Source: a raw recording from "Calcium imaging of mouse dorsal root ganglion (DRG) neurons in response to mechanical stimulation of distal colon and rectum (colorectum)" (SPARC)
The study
The authors remove the mouse colorectum with its spinal nerves and DRGs (T12 to S1), keep them alive in warm Krebs solution, and stimulate the colorectum mechanically and chemically to find which DRG neurons respond and where they lie.

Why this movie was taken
It is one of many recordings made to map colorectal sensory neurons across ganglia. It shows the L1 DRG of mouse 20201008 (saline group; sex and age not given). VGLUT2 sensory neurons express GCaMP6f, brighter when calcium rises. According to the file name, the stimulus is graded colorectal distension (steps from 15 to 60 mmHg); onset times are not recorded. Only a small share of a ganglion's neurons serve the colon. Left: widefield fluorescence, reduced in size. Right: the same field, aligned, showing each spot's rise over baseline relative to its surroundings (black none, white 7%), lightly smoothed in space and time. It hides whole-field changes; movement, focus shifts or debris can light it up, and rings or crescents are probably dust. The 175 frames are one in 7 of 1225, so brief events may be missed. No time stamps or scale; complete recordings last about 30 to 35 s. The recording was not selected and may be uneventful.

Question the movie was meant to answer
Do any neurons in this ganglion change their calcium signal during colorectal distension, and if so where and when?

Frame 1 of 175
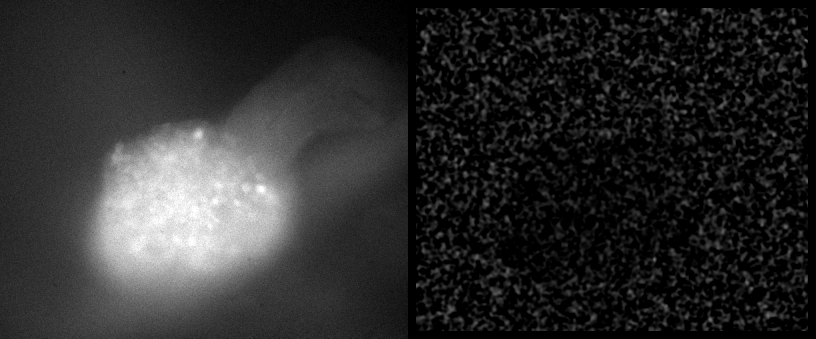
The L1 dorsal root ganglion is a packed cluster of sensory cell bodies, seen here as a granular, glowing mass continuous with a much dimmer trunk of axons, either spinal nerve or dorsal root. Each neuron sends one axon branch to the periphery and another to the spinal cord. A minority in L1 reach the colorectum, in mice mainly through the lumbar splanchnic nerves. When distension stretches their endings, mechanically gated channels should depolarize them. Spikes then travel up the axon and can invade the soma, where voltage-gated calcium channels open and GCaMP6f brightens. Graded pressure should separate low-threshold neurons from high-threshold ones, the latter probably including nociceptors.

At this moment the ganglion gives no sign of evoked activity. The relative-change map carries only fine noise, weaker over the bright ganglion, with no cell-sized spot standing out, including around the nerve junction. Several somata, notably a group on the side near the trunk and one at the ganglion's edge, already outshine their neighbours. That reflects standing GCaMP6f brightness: more indicator, higher resting calcium, a shallower position or possibly damage. It does not mark them as colonic neurons; only a rise above this baseline during distension would suggest that.

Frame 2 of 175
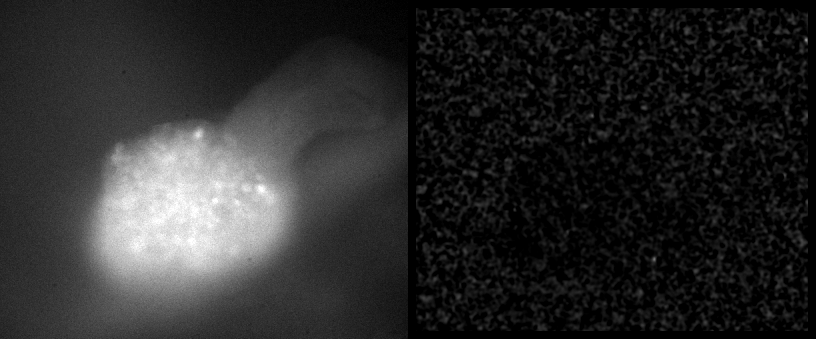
The ganglion's neurons stay at resting calcium over this step, with no soma rising above its baseline. If the recording is of typical length, the step covers only about 0.2 s. That is long enough for a spike burst to begin brightening GCaMP6f, so a neuron firing strongly now should have started to stand out, although one or two spikes could be lost in the noise. The bright somata near the trunk and at the ganglion's edge hold their brightness and are silent on the relative-change map, which supports reading them as standing indicator signal rather than ongoing activity. Two faint specks on the map, at the ganglion's upper and lower margins, lie beside small dark particles and are probably debris.

The quiet fits either a colorectum not yet distended or pressure still below the threshold of any colonic afferents here; without an onset time, the two cannot be separated.

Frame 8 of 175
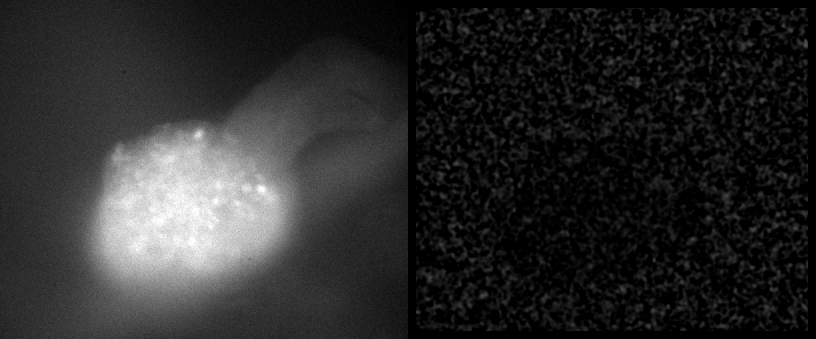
The ganglion's neurons remain at resting calcium for roughly another 1.2 s, assuming a typical recording length. No soma rises above baseline for several frames in a row, and the relative-change map holds only flicker that reshuffles from frame to frame. This quiet says more than the earlier single step: a soma invaded by a sustained spike train should accumulate calcium over this time and stay lit as a fixed, cell-sized spot. Sparse spikes could still be lost in the noise or in out-of-focus light from deeper cells.

The standing bright somata near the trunk and at the edge also hold steady, so none shows detectable spontaneous bursting. That fits other work in which most uninjured DRG neurons are silent without a stimulus. In the last frame or two the ganglion just begins to slide toward its trunk, by only a few hundredths of a soma's width. That is too little to interpret yet, but the nerve ties the ganglion to the colorectum, so the slide is worth following. Up to here the colonic afferents were probably not being stretched.

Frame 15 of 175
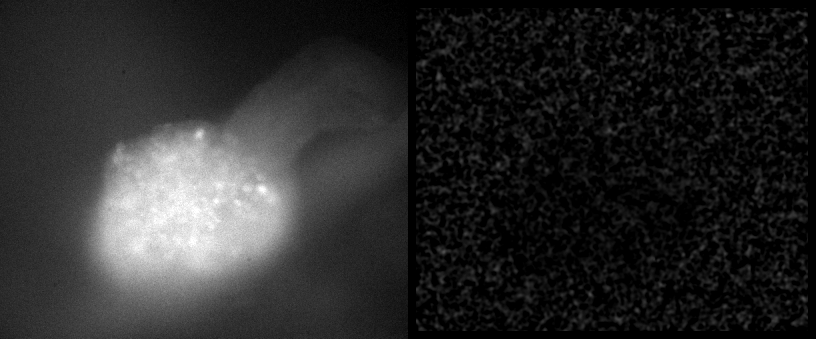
The ganglion is drawn slightly toward its trunk over this stretch of about 1.3 s (assuming a typical recording length), while its neurons stay at resting calcium. The slide builds smoothly to about a tenth of a soma's width and carries all the somata together. A smooth pull toward the nerve could mean that the colorectum has begun to fill and is tugging on its attachments, though bath flow or stage drift could do the same, and no pressure record decides it.

No soma brightens and holds from one frame to the next, and the relative-change map shows only reshuffling noise over the cell bodies and the trunk. Any colonic neuron in view that fires tonically or in repeated bursts should have shown itself in nearly 3 s. If this is the start of inflation, low-threshold afferents would be the first expected to fire, and none is detectable in focus. Few or no colonic somata may lie in this focal plane, since only a small share of L1 neurons serve the colon.

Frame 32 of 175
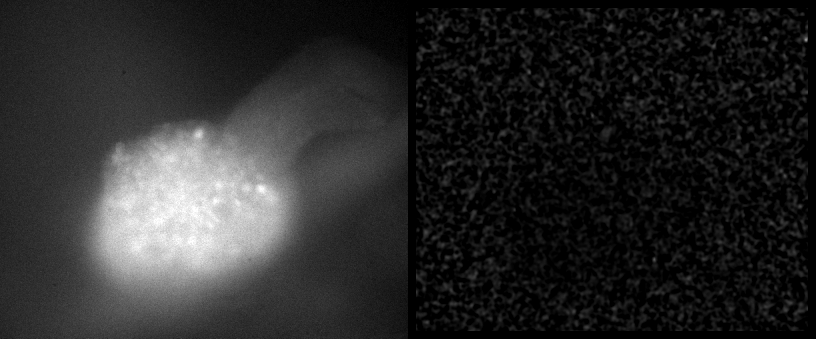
The ganglion stays pulled toward its trunk for most of this interval, about 3 s if the recording is of typical length, then springs most of the way back at its end. The hold lasts 4 to 5 s from its start, with a smooth rise and an abrupt release. That resembles one pressure step: the group that described this kind of preparation used 5-s distension steps of 15, 30, 45 and 60 mmHg (PMC6513768). If so, the first and gentlest step has probably just ended, but one displacement could still be chance movement.

The neurons give no convincing response to it. The bright soma at the ganglion's edge carries a weak, cell-sized patch on the relative-change map over the last second or so, and one or two fainter patches lie over the cell bodies toward the bright group. The edge soma's rise is only about half a percent, comes late in the hold and does not end with the release, so movement of a bright cell on a steep edge explains it at least as well as calcium entry. A tiny speck that sharpens at the lower margin as the ganglion springs back sits beside a dark particle and is too small to be a soma.

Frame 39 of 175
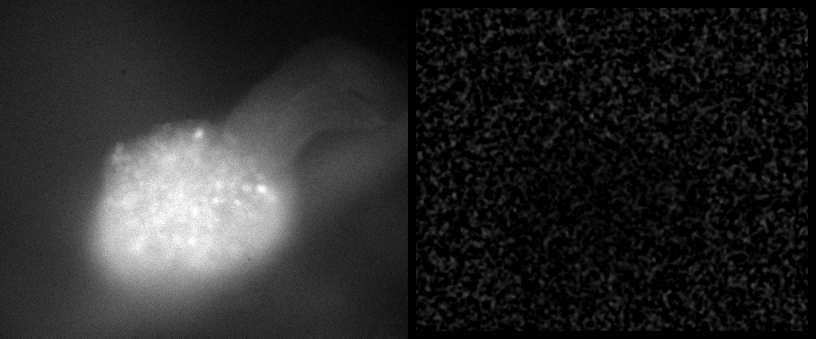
The ganglion now rests near its starting position and its neurons remain at resting calcium for about 1.3 s, assuming a typical recording length. If the earlier hold was a pressure step, this is the pause that follows it, and no soma shows the decaying glow that a cell driven to fire throughout the step should carry into it.

The weak patches over the cell bodies toward the bright group sink back into the flicker. The one on the edge soma lingers, still only about half a percent above its baseline, neither growing nor decaying. A discharge driven by stretch should weaken once the pull is released, so a signal that small and indifferent to the release is more likely slow drift in how a bright cell on the ganglion's rim is imaged. The other bright somata keep their standing brightness, and the trunk shows no localized rise. Low-threshold colonic afferents are therefore either absent from the focal plane or firing too sparsely to detect.

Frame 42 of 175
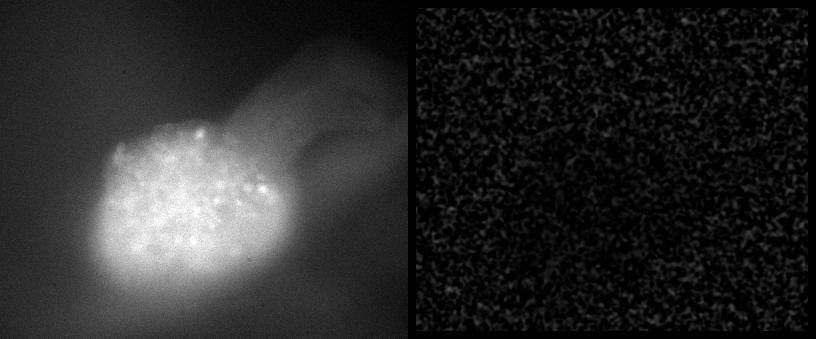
The ganglion is pulled toward its trunk a second time, abruptly and slightly further than before, while its neurons remain at resting calcium over this short step of about 0.6 s (typical length). All the somata move together, which is tissue movement rather than firing, since calcium entry would light individual cell bodies. The relative-change map shows at most faint streaks near the margin.

The repetition matters. A second pull in the same direction, after a pause of under 2 s, suits stepped filling of the colorectum tugging through the attached nerves better than bath flow, which would hardly start and stop so cleanly. It is probably the onset of a second, higher pressure step, although no pressure record confirms it. The edge soma's half-percent excess does not jump with the pull, which further weakens the case that it reports stretch-driven spikes. Half a second is short, but afferents firing briskly at the onset should begin to show.

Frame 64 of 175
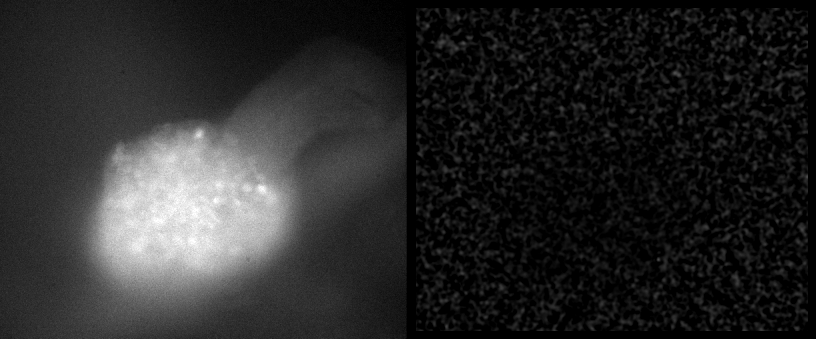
The ganglion stays pulled toward its trunk for this whole interval, about 4 s if the recording is of typical length, yet its neurons remain at resting calcium. The hold is about a fifth of a soma's width, larger than the first and again 4 to 5 s long, so it is probably the second step of a rising pressure series. No soma, whether in the bright group near the trunk, at the ganglion's edge or among the dimmer cells, rises in step with it and holds. The strongest flicker lies over the dim trunk and background, where few photons make relative noise larger, so it does not indicate axonal calcium.

If the series follows the group's published protocol, this step would be 30 mmHg. In their lumbosacral recordings low-threshold afferents respond at every step and high-threshold ones join from 30 mmHg (PMC6513768), so both kinds could be active now. Their absence suggests that no strongly responding colonic soma is in focus, or that pressure or conduction fails somewhere along the path.

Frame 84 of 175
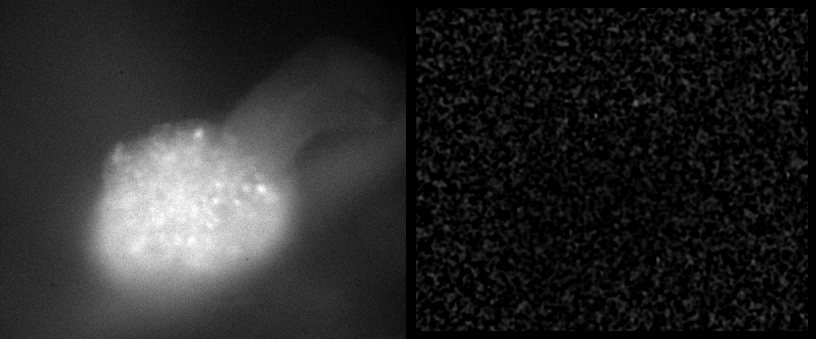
The ganglion is released, rests for under 2 s and is then pulled toward its trunk a third time, to about a quarter of a soma's width, while its neurons stay at resting calcium. The interval lasts about 3.7 s on a typical recording length and ends almost halfway through the movie, near 15 s. Three pulls of increasing size, evenly spaced, are hard to explain by bath flow or drift. They probably trace the colorectum being filled in steps and tugging on the nerves, this one likely the third.

No soma brightens at the release, during the rest or at the new pull. In the latest frame the relative-change map shows a few faint specks just outside the upper margin, beside the trunk and next to the dark particle at the lower margin. They are smaller than a cell body and appear while the tissue is displaced, so dust against moving tissue explains most of them better than calcium entry. The bright somata keep their sharpness, so loss of focus is not hiding responses in superficial cells. Deeper colonic neurons could still fire unseen beneath the haze.

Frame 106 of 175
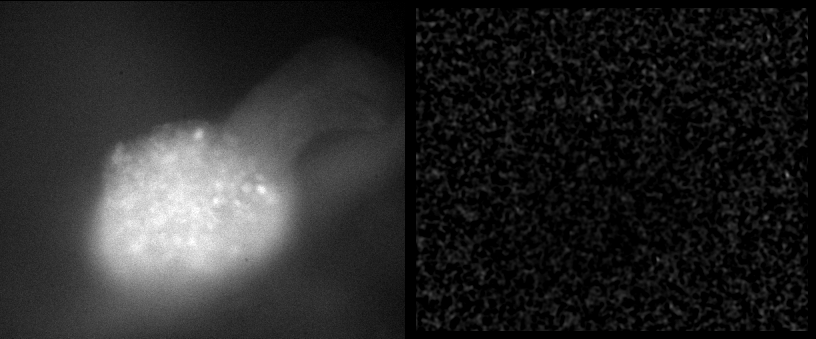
The ganglion is held toward its trunk through the third pull, released, and starts a fourth as the interval ends, with its neurons at resting calcium throughout. This takes about 4 s on a typical recording length and brings the movie near 19 s. The hold again lasts 4 to 5 s and the rest under 2 s, a regularity that fits stepped distension. On the published 15, 30, 45 and 60 mmHg series (PMC6513768) the finished step would be 45 mmHg, well into the noxious range. No soma in the bright group, at the edge or among the dimmer cells brightens during it or fades after it.

A faint, irregular streak appears on the relative-change map where the trunk leaves the ganglion just as the tissue springs back, and is gone within about half a second. Axons fill that junction, but a volley in a few colonic fibres would scarcely show there without a soma rising as well, so shifting tissue edges explain it. A tiny speck over the distal trunk is present during the pulls and absent during the rest, which suits dust. The bright somata stay as sharp as before, so sensitivity to superficial responses is not lost.

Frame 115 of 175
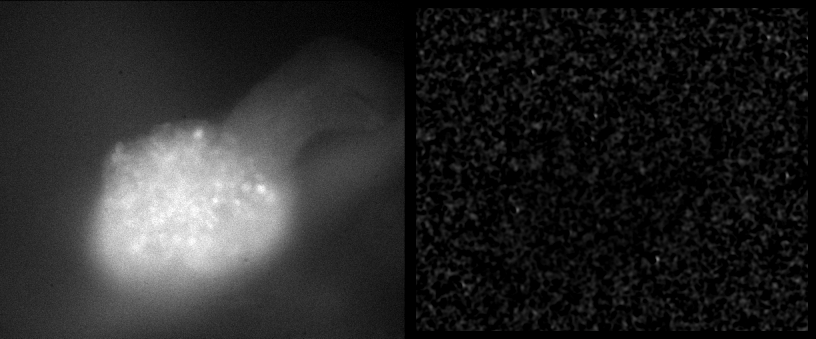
The ganglion reaches its largest displacement, about a third of a soma's width toward its trunk, and is held there, while its neurons stay at resting calcium for about 1.6 s (typical length), bringing the movie near 21 s. As the fourth and largest of an evenly timed series, this is probably the top distension step, where high-threshold afferents should fire hardest. No soma in the bright group near the trunk, at the edge or among the dimmer cells brightens.

What the relative-change map does show is a scatter of tiny fixed specks over the distal trunk, above the ganglion, beside the dark particle at its lower margin and just inside the margin away from the trunk. They hold for as long as the pull holds, which alone would suit sustained firing. But calcium entering an invaded soma should fill the whole cell body, and these points are much smaller, several lie where there are no somata, and no matching cell brightens. Displacement of the ganglion against stationary dust explains them. The strongest pull so far recruits no detectable colonic neuron in focus.

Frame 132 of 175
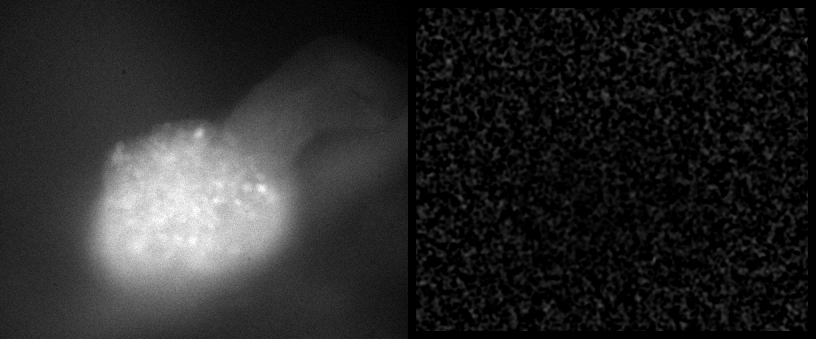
The ganglion stays at its largest displacement for most of this interval, about 3 s on a typical recording length, then springs back within about half a second, near 24 s, with its neurons at resting calcium. The hold matches the earlier three in length, so its end probably marks the release of the fourth and highest pressure step. No soma in the bright group near the trunk, at the edge or among the dimmer cells brightens during the hold, and none shows a decaying signal after it. One faint, diffuse patch appears over the cell bodies on the side away from the trunk, but it is gone within about half a second and barely exceeds the noise.

The release settles the fixed specks, which nearly all vanish as the tissue returns. Separate neurons silenced by falling pressure could also switch off together, but specks lying off the tissue do the same, so dust is the right reading. The pull proves only that the colorectum or its attachments moved. It does not show that the nerve endings were intact or that their spikes reached this ganglion.

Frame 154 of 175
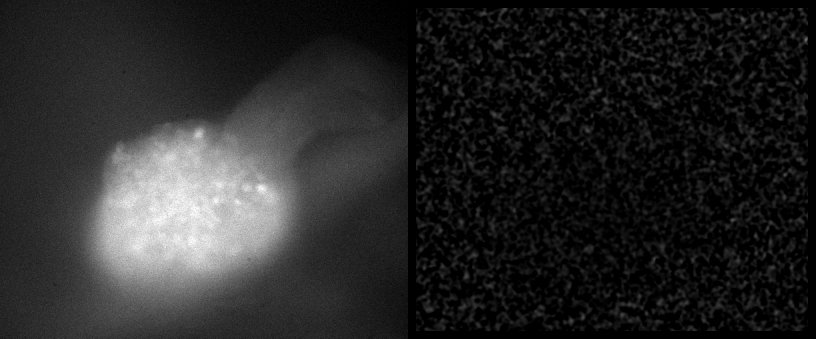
The ganglion sits still near its starting position and its neurons stay at resting calcium for about another 4 s, assuming a typical recording length, bringing the movie near 28 s. The pause is already longer than the gaps between the four pulls and no fifth follows, so the distension series has probably finished. No soma in the bright group near the trunk, at the edge or among the dimmer cells shows a lingering afterdischarge or a slow decay, and the relative-change map shows only reshuffling noise. The fixed specks stay away while the tissue is still, as dust should.

Sparse sampling is unlikely to explain the quiet during the pulls. Sensory cell bodies are large and usually clear a burst's calcium over a second or more, so frames about 0.2 s apart should catch a discharge sustained through a hold of 4 to 5 s. Either L1 has few or no responsive colonic somata in this plane, or the stimulus or conduction failed to reach them. The bright somata still outshine their neighbours by the same margin, so their standing signal does not depend on distension.

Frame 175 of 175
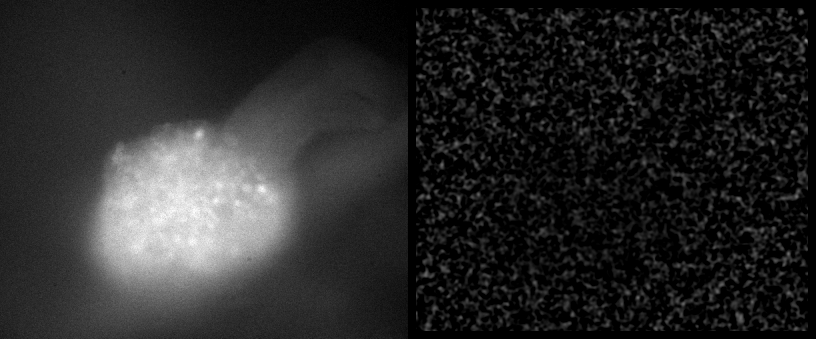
The ganglion's neurons finish the recording at resting calcium. Over the last 4 s or so, assuming a typical length, the tissue stays near its starting position and no soma brightens and holds. The relative-change map grows livelier only in the final frame, over trunk, background and ganglion alike, probably extra noise where the temporal smoothing runs out of frames. The whole ganglion ends about 6% dimmer, but the trunk and background fade too, so this is mainly bleaching rather than falling calcium.

Four graded pulls on the ganglion probably mark the distension steps, and no L1 neuron in focus responded detectably to any of them. In an L6 ganglion of another mouse in this series, neurons brightened on the same on-off rhythm, one only in the last two steps, so such responses can be seen in this preparation. Thoracolumbar ganglia hold fewer colorectal neurons than lumbosacral ones (PMC12401814), and about a third of splanchnic afferents are mechanically insensitive (PMC6288476), so a quiet plane is plausible. A damaged afferent path or responders lying deep remain possible. High potassium would test whether these neurons can signal, and a colonic tracer whether any supply the colorectum.

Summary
Colorectal afferents turn stretch of their endings into spikes. When spikes invade the soma in the DRG, calcium enters and GCaMP6f brightens, so a responding L1 neuron should appear as a cell-sized spot that rises and then decays. Over about 30 to 35 s (all times assume typical length), no soma in focus did this. The stimulus nevertheless left a mechanical trace: the ganglion was pulled toward its trunk four times, each pull larger than the last (roughly a tenth, a fifth, a quarter and a third of a soma's width), each held about 4 to 5 s with pauses under 2 s. The holds span about 1.5 to 6 s (frames 8-31), 8 to 12 s (41-64), 14 to 18 s (74-97) and 20 to 24 s (106-129). These match in number and roughly in length the 5-s steps of 15, 30, 45 and 60 mmHg described for this kind of preparation (PMC6513768). Several somata were bright from frame 1 and kept their margin over their neighbours to the end, apart from a slow fade shared with the trunk and background. A half-percent excess on the edge soma around frames 26-42 did not follow the pulls. Tiny fixed specks came and went with the displacement, on and off the tissue, as dust would.

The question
No neuron in focus shows a detectable calcium change during any of the four likely distension steps, so there is no response to locate. Frames 64 and 115 show the quiet best, because they fall within the second and fourth holds; frame 154 shows the quiet afterwards. The inference that the pulls are the steps is strong but indirect, since pressure was not recorded. It is supported by a second recording of this ganglion, which moves on the same schedule, and by an L6 recording from another mouse, in which neurons brighten on the same on-off rhythm, by several percent against their surroundings. A sustained rise of that size in a superficial soma would have been seen here. The movie therefore argues against strong firing to distension among focused cells, but cannot show that L1 ignores it: deeper cells are hidden by haze, weak or brief responses could be lost, and nothing shows that the afferent path was intact.

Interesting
1. The ganglion itself reports the stimulus. Its graded, stepped displacement is clear; that colorectal filling pulls it through the attached nerves is very likely but not proven. Such movement could date distension in recordings without a pressure trace, and can also create false responses at dust or bright rims. Synchronized pressure recording, with and without slack in the nerve, would test it.

2. The likely noxious steps recruit no focused neuron. L1 may hold few colonic somata in this plane (thoracolumbar ganglia have fewer than lumbosacral ones, PMC12401814), its afferents may be mechanically insensitive, as about a third of splanchnic ones are (PMC6288476), or conduction may have failed. I am fairly confident about the absence of strong bursts, not about single spikes. Electrical stimulation of the nerve, then high potassium and a colonic tracer, would separate these.

3. A few somata near the trunk and rim stay much brighter than their neighbours through every step. They could have more indicator, higher resting calcium, damage or a shallower position. The difference is clear, its cause unknown. Calcium-insensitive excitation of GCaMP, a dead-cell dye and confocal depth sections would separate these.

